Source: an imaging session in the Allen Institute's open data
# A motor cortex that fell quiet, recovered, and appeared to learn

A single neuron in this mouse's motor cortex was given control of a water spout. At first it brought the spout in slowly and often failed. Five minutes later it was succeeding on every trial, in half the time, and it went on to burst four times as often as it had at the start. That looks like a cell learning its job.

The minutes before the task suggest something else. At rest, with nothing to earn, the same neuron burst more often than it did over the successful part of the task. In the first trials it was quiet, along with most of its neighbours. Performance improved as the whole patch of cortex came back. The improvement came mostly from a slow brightening, perhaps only partly neural, that the neuron shared with the cells around it. Little came from its own bursts.

## The circuit and the experiment

Layer 2/3 of motor cortex combines sensory and thalamic input and passes the result to the deeper layers that command movement. Its excitatory cells connect sparsely to one another and share a dense network of inhibitory cells. Other work shows that reward can reshape this circuit's activity within minutes. In the task used here, Daie and colleagues (2026, preprint) found that the rewarded cell typically raised its activity more than its neighbours did, and that brief bursts produced most of the spout's travel.

This session followed 85 hand-picked cells, 120 micrometres deep in the primary motor cortex of a six-month-old, water-restricted female. The mouse carried a transgene, Ai230, that pairs the calcium indicator XCaMP-G with the light-gated channel ChRmine, so cells could be both watched and stimulated. The records do not say whether these cells were excitatory or inhibitory, or how much training the mouse had had.

Each trial began with a tone. Whenever the chosen cell, the conditioned neuron, was brighter than a fixed threshold, the spout advanced at a speed proportional to the excess. It had ten seconds to travel seven millimetres, after which a lick released water. The next trial waited for the neuron's signal to fall low. The task ran for 140 trials over 26 minutes and began seven minutes after a four-minute recording of rest. Before the rest and after the task, a laser stimulated 55 of the other cells one at a time.

Brightness here includes light from the neuropil, the mesh of axons and dendrites around each cell. A burst means a brief rise of at least 50% above a cell's recent baseline, probably several spikes.

## The circuit was quiet when the task began

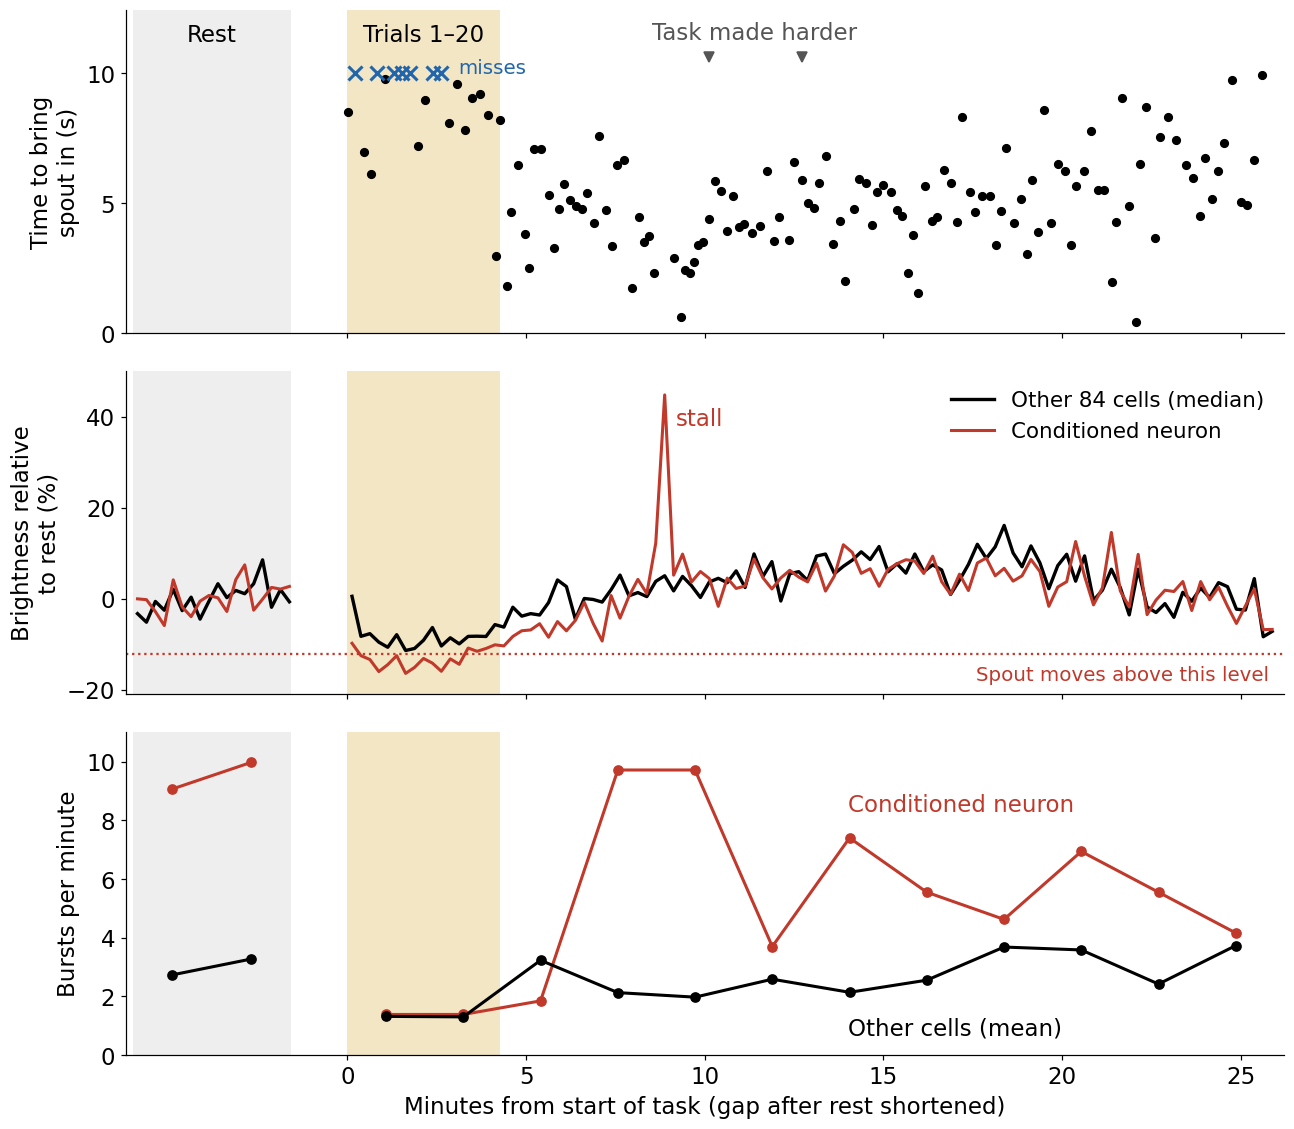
The conditioned neuron missed seven of the first 13 trials and none of the remaining 127. The median trial took 9.1 seconds in trials 1–20 and 4.4 seconds in trials 21–54. The experimenter then made the task harder in two steps, cutting the spout's response to the neuron by 38% in all. The neuron kept succeeding, in a median of 5.4 seconds, slowing to 6.5 over the last 20 trials as the field dimmed again.

The poor start coincided with a hush across the field. Within about 20 seconds of the first tone, the population had dimmed. Over the first 20 trials the typical cell was 8% dimmer than at rest. The conditioned neuron, already dim at the first tone, was 13% dimmer, and its burst rate dropped from 9.6 per minute to 1.4. The other 84 cells dropped from an average of 3.0 bursts per minute to 1.3, and 64 of them declined. They also fluctuated together less: the typical correlation between two cells fell from 0.23 to 0.14.

After about four minutes the hush lifted. Burst rates rose in 76 of the 84 cells, to an average of 2.8 per minute for the remainder of the task. The conditioned neuron followed about two minutes later and averaged 5.9 per minute. In the stimulation period after the task, when it controlled nothing, it burst 6.2 times per minute.

The conditioned neuron's gain was the fourth largest of the 85, which leaves room for some specific effect of reward. But busy cells generally had more to regain. The 16 other cells that burst more than five times a minute at rest went from 9.2 to 3.6 and back to 6.9, a shallower version of the same course. Picking cells for being busy, as was probably done for the conditioned neuron too, somewhat inflates their resting rates.

A change of brain state is the likeliest cause of the hush, since bursts fell just as steeply in the cells that dimmed least. Engagement in a task is known to damp slow, shared fluctuations throughout mouse cortex, including its somatomotor regions (Jacobs and colleagues, 2020). One guess is that a thirsty mouse became still and intent on the spout, and that this withdrew the drive which fidgeting normally supplies to motor cortex. Pupil size and body movements were not available to test it.

## A shared slow rise sped the spout

The threshold lay 12% below the conditioned neuron's resting brightness. The early dimming therefore placed the cell almost exactly on it, where the spout could only creep forward on flickers of measurement noise. From trial 21 onward the cell's level between bursts averaged 16% higher than in those first trials, and the rest of the field was 14% higher. The two slow time courses correlated at 0.86. With the cell now above threshold even between bursts, the spout advanced steadily.

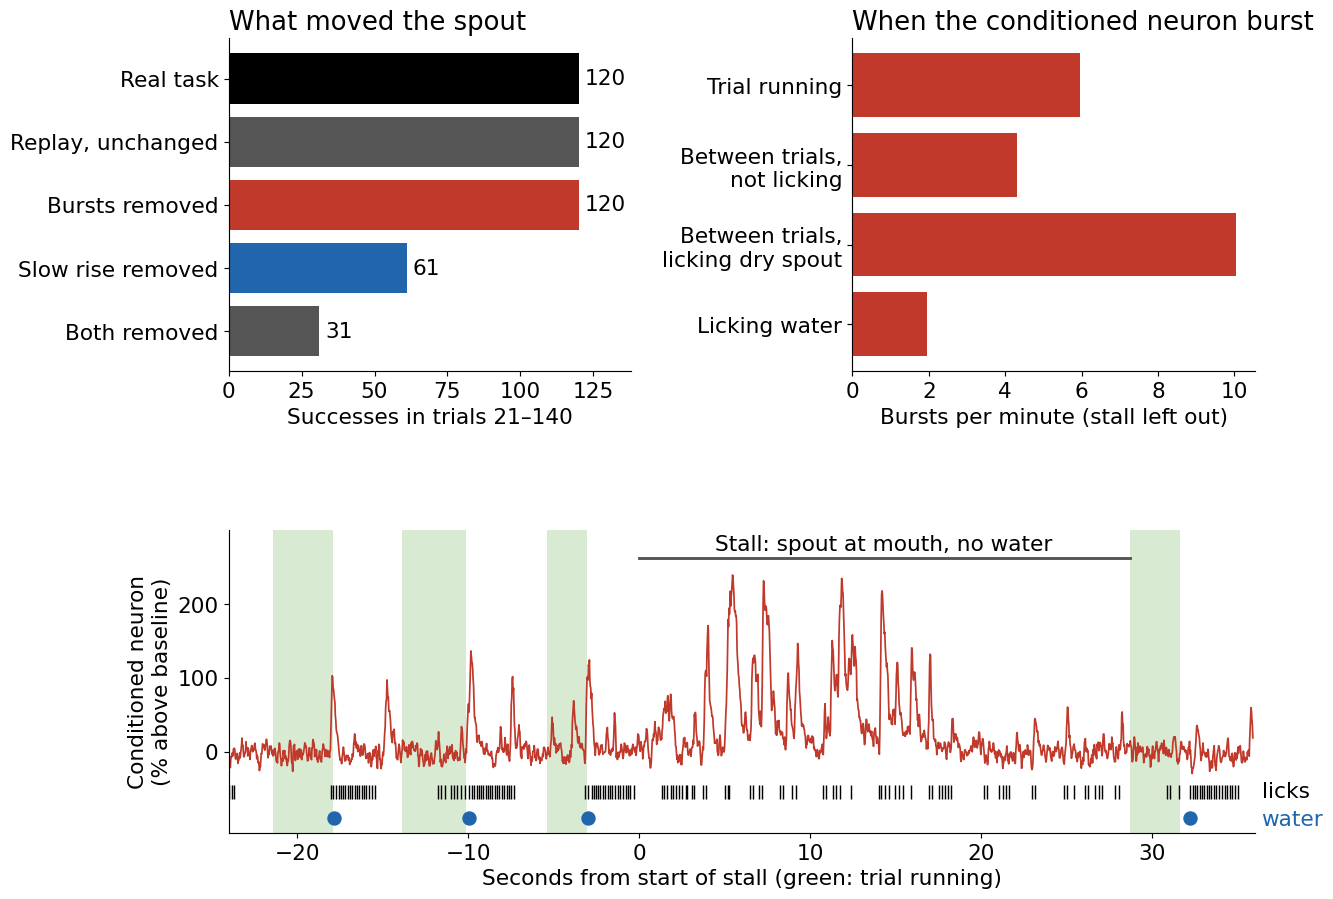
The rule linking neuron to spout is simple enough to replay on altered versions of the cell's activity. Replaying the unaltered activity predicts real trial durations well, with a correlation of 0.94. With the bursts removed, all 120 later trials still succeed, and the median replayed trial slows only from 5.1 to 5.7 seconds. With the bursts kept but the slow rise removed, only 61 succeed. At the original, easier setting, 116 would succeed without the rise, but they would take twice as long.

The slow rise supplied about half of the drive to the spout, bursts about 15%, and small flickers the remainder. Of those 120 trials, 74 contained no burst. The neuron's resting activity, recorded before any reward, would have brought in the spout every time at the original setting, in a median of 4.1 seconds. That matches the apparently learned performance. After the task, still bursting but dim again, it would typically have needed 7.3 seconds.

Movement of the tissue probably contributed to the rise. The cells that rose most were those most sensitive to shifts in depth outside the task, with a correlation of 0.68. During the first stimulation period the field also switched between two levels 12% apart, in step with a small sideways shift of the image and with much the same pattern across cells. Yet cells insensitive to depth still rose by about 11% in the task, which leaves room for firing, neuropil activity and blood flow. Brightness is no pure measure of firing: after the task the field was 14% dimmer than at rest while cells burst freely. Whichever cause dominated, the rise was mostly common to the neighbourhood.

## The conditioned neuron did not time its bursts to the trial

A cell under skilled control should fire when firing pays. After trial 20, this one burst 6.0 times per minute while a trial was running and 5.9 times per minute between trials. Leaving out one exceptional episode, described below, lowers the second figure to 4.8. The tone evoked no response in it. Sliding its activity 3 to 30 seconds out of register with the tones leaves the replayed performance unchanged, at a mean of 5.0 seconds per trial.

The cell did brighten by about 8% in the half second before the spout arrived, which resembles a motor command. Yet the out-of-register replays produce a 7% rise as well. A burst tends to finish a trial, so trials tend to finish on bursts.

Its bursts came with wider activity. The other cells brightened by 5–6% in the half second after a burst began, and the figure was nearly the same at rest, during the task and afterwards. The neuron seems to have kept its place in an existing network, perhaps one driven by the mouse's own movements. It also had little reason to change, because the spout arrived whether it burst or not.

## The same neuron burst at a dry spout and paused for water

One episode stands out. About nine minutes in, three consecutive rewards each coincided with a burst. The next trial then failed to start for 29 seconds, against a usual wait of 1.4 seconds, while the neuron's signal stayed high. The spout remained at the mouth and gave nothing. The mouse licked it 64 times, and the conditioned neuron fired 14 bursts in about 15 seconds, several of which tripled its brightness. Nearly all began within 0.2 seconds of a lick, although only 60% of that stretch lay so close to one. The field as a whole was no more active than usual. By firing, the neuron was postponing the next reward.

A weaker form of this pattern held through the other later trials. Between trials, the cell burst 10 times per minute during licks at the dry spout, about 4 times per minute without licking, and twice per minute during licks for water. In the second beginning just after water arrived, it burst once across all those trials, where its average rate predicts ten bursts. These rates are rough, resting on 15 bursts with dry licks and seven with water, and bursting itself prolonged the time at the dry spout.

Tongue movement alone cannot explain this, and neither can the brain motion that licking causes, because drinking involves vigorous licking too. The cell may follow an effortful reach or a shift of posture that stops once water comes. It is tempting to think that three lucky rewards briefly reinforced such an action, and that the mouse repeated it when the water stopped. Dry licking in the first 20 trials produced only two bursts in 71 seconds, which fits that idea but also fits the general hush. One episode cannot decide between them.

## Few cells anticipated the first lick

The mouse tracked the spout. Its first lick came a median of 1.0 second before the spout finished travelling, typically with about 1.6 millimetres still to go. The imaged cells gave little warning of it. Between 0.6 and 0.15 seconds before contact, the population was only 0.6% above its level about a second earlier, with five cells reliably brighter and one dimmer.

The strongest of the five was the conditioned neuron, and its lead came entirely from the 28 of 134 first licks that followed a burst. The simplest reading is that the burst pulled the spout closer and the mouse responded.

The population changed abruptly in the last tenth of a second before contact. Over the next 0.6 seconds, 39 cells brightened and nine dimmed. Some of this is probably mechanical. The brain shifted about three micrometres in depth as licking began, and the pattern across cells resembled their sensitivity to such shifts outside the task, with a correlation of 0.56.

The tone clearly excited just one cell, which brightened by 13% with an onset of about a tenth of a second and did so in both halves of the session. Fourteen cells dimmed slightly, perhaps as activity from the previous reward faded. This patch therefore seems to accompany licking more than prepare it. Preparation may take place in more frontal cortex, or in cells that were not picked.

## Drinking split the population, and the gap widened

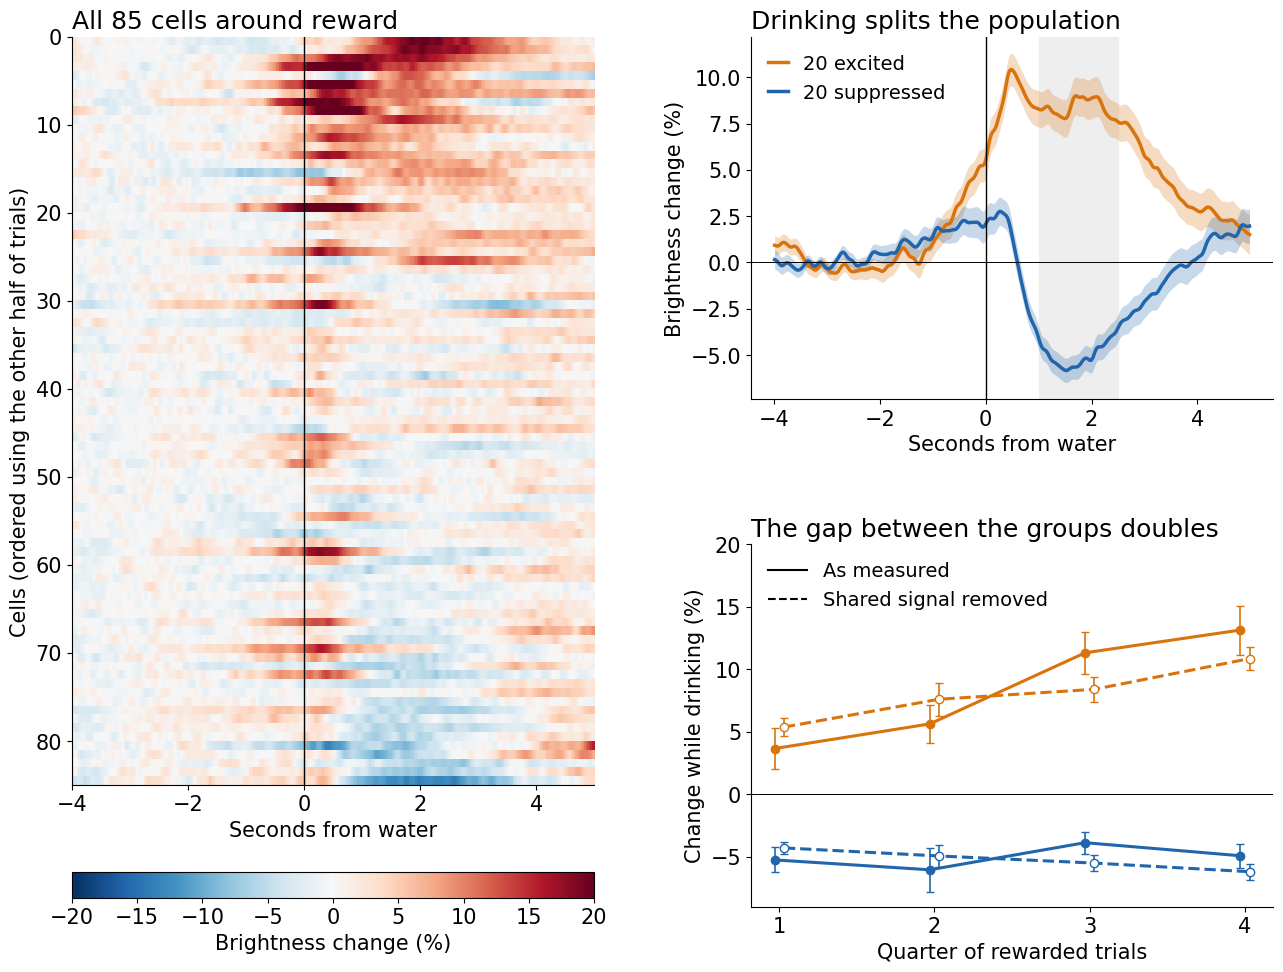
Between one and 2.5 seconds after water arrived, the average cell was barely brighter than it had been a few seconds before the reward. That average hid two opposing groups. Twenty cells were excited, by a median of 7%, and twenty were suppressed, by a median of 5%. Chance would put about one cell in the two groups combined. The excited group began rising with the first licks, before the water. The suppressed cells fell about half a second after the water, reached their lowest point near 1.5 seconds and recovered by about four seconds.

This division is much more secure than the response to the first lick. The pattern across cells repeated between alternate trials with a correlation of 0.94 and was unrelated overall to their sensitivity to depth shifts. Of the 40 cells, 38 kept their effect after allowing for measured brain motion, and all 40 kept it after allowing for the signal common to the field.

Cells also kept their sides: 38 of the 40 responded in the same direction in both halves of the session. What changed was the gap between them, which doubled. The excited group's response grew from 3.7% in the first quarter of rewarded trials to 13.2% in the last, while suppression stayed near 5%. Part of that growth was shared by the whole field. With the shared signal removed, excitation grew from 5% to 11% and suppression deepened from 4% to 6%.

More licking cannot account for the growth, since licking in that window slowed from 6.1 to 3.9 licks per second. Changing brain motion may account for some, because depth-sensitive cells grew most, with a correlation of 0.51. Late in the session the mouse appeared to be losing interest, leaving four of the last 11 rewards uncollected.

Suppression during drinking could reflect local inhibition, or the loss of input related to whatever the mouse stops doing in order to drink. The widening gap might follow satiety, a changing drinking posture or earlier ends to licking bouts. These are guesses, but a task response can evidently change within 26 minutes in cells with no control over reward.

## Single cells had little hold on their neighbours

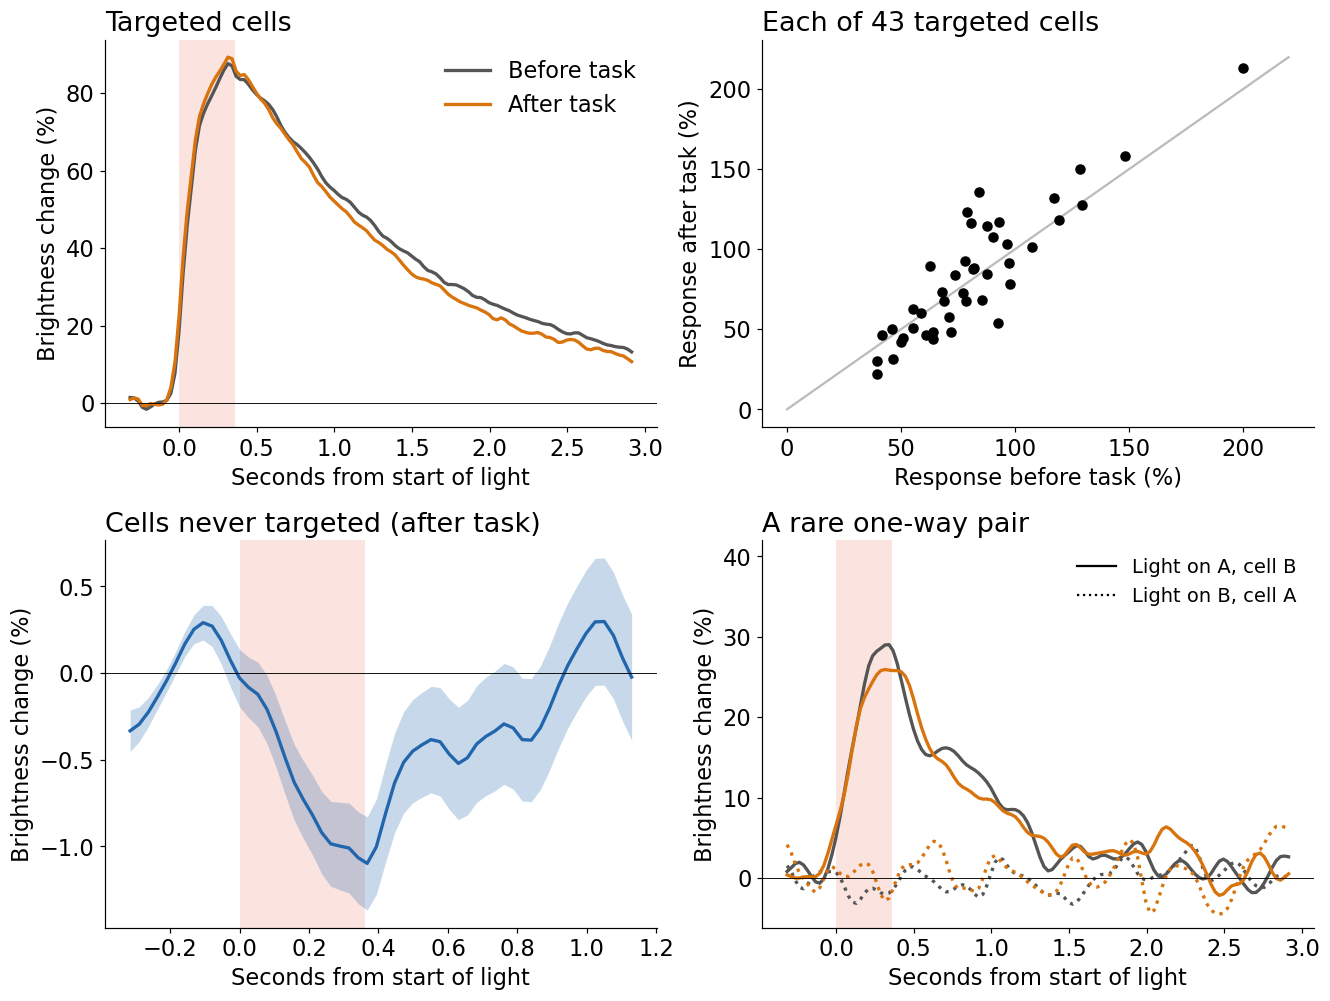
Direct stimulation asks whether one cell could have moved this network. Each target received about a third of a second of light, and the same sequence of 1,100 stimuli ran before and after the task. The order and timing had to be inferred from the cells' responses. The two blocks independently named the same target on 70% of stimuli, against about 2% by chance, and 43 targets could be followed with confidence.

These cells brightened by a median of 78% both before and after the task, and took about a second to fall halfway back. Strong responders stayed strong, with a correlation of 0.89 between blocks, although a few cells gained or lost reliably. The task left no general change in how readily they could be driven.

Their firing rarely had a large effect on others, though changes below about 7% would usually have been missed. Among 2,322 pairings of a target with another cell, only six showed clear excitation in both blocks. Four of the six were two mutual pairs, which may simply be close neighbours catching each other's light. In the clearest one-way pair, stimulating one cell raised the other by 24% in both blocks, while the reverse gave 2% or less. That could be a strong connection or light falling on a dendrite. No target detectably drove the conditioned neuron, which was tested only after the task.

Clear suppression was about as common. In seven pairings, where chance predicts fewer than one, the other cell dimmed by 7–11% in both blocks. One cell was suppressed by three different targets. Stray light on ChRmine should excite, so these pairs suggest real inhibition, either relayed or from targets that were themselves inhibitory.

The usual effect was slightly negative. The 30 cells that were never targeted dimmed by 0.8% on average, most deeply as the light ended, and recovered within a second. Targetable cells not being stimulated dimmed by 0.7% in both blocks. In auditory and parietal cortex, single excitatory neurons excite a narrow zone and suppress a diffuse surround (Khoury and colleagues, 2025), and shared inhibitory cells could produce the same result here. However, the dip did not reliably deepen with stronger target responses, so a side effect of the stimulation remains possible.

## What this session suggests

In this one mouse, few cells measurably influenced one another, while burst rates across the field changed about twofold within minutes. A spout attached to one cell's raw brightness reported largely on slow changes shared across that field, some of them probably mechanical. The session does not contradict selective learning in other animals, and it cannot exclude that reward encouraged the field-wide recovery. It does show that a steep learning curve can arise while the rewarded neuron merely climbs back toward the activity it had at rest.

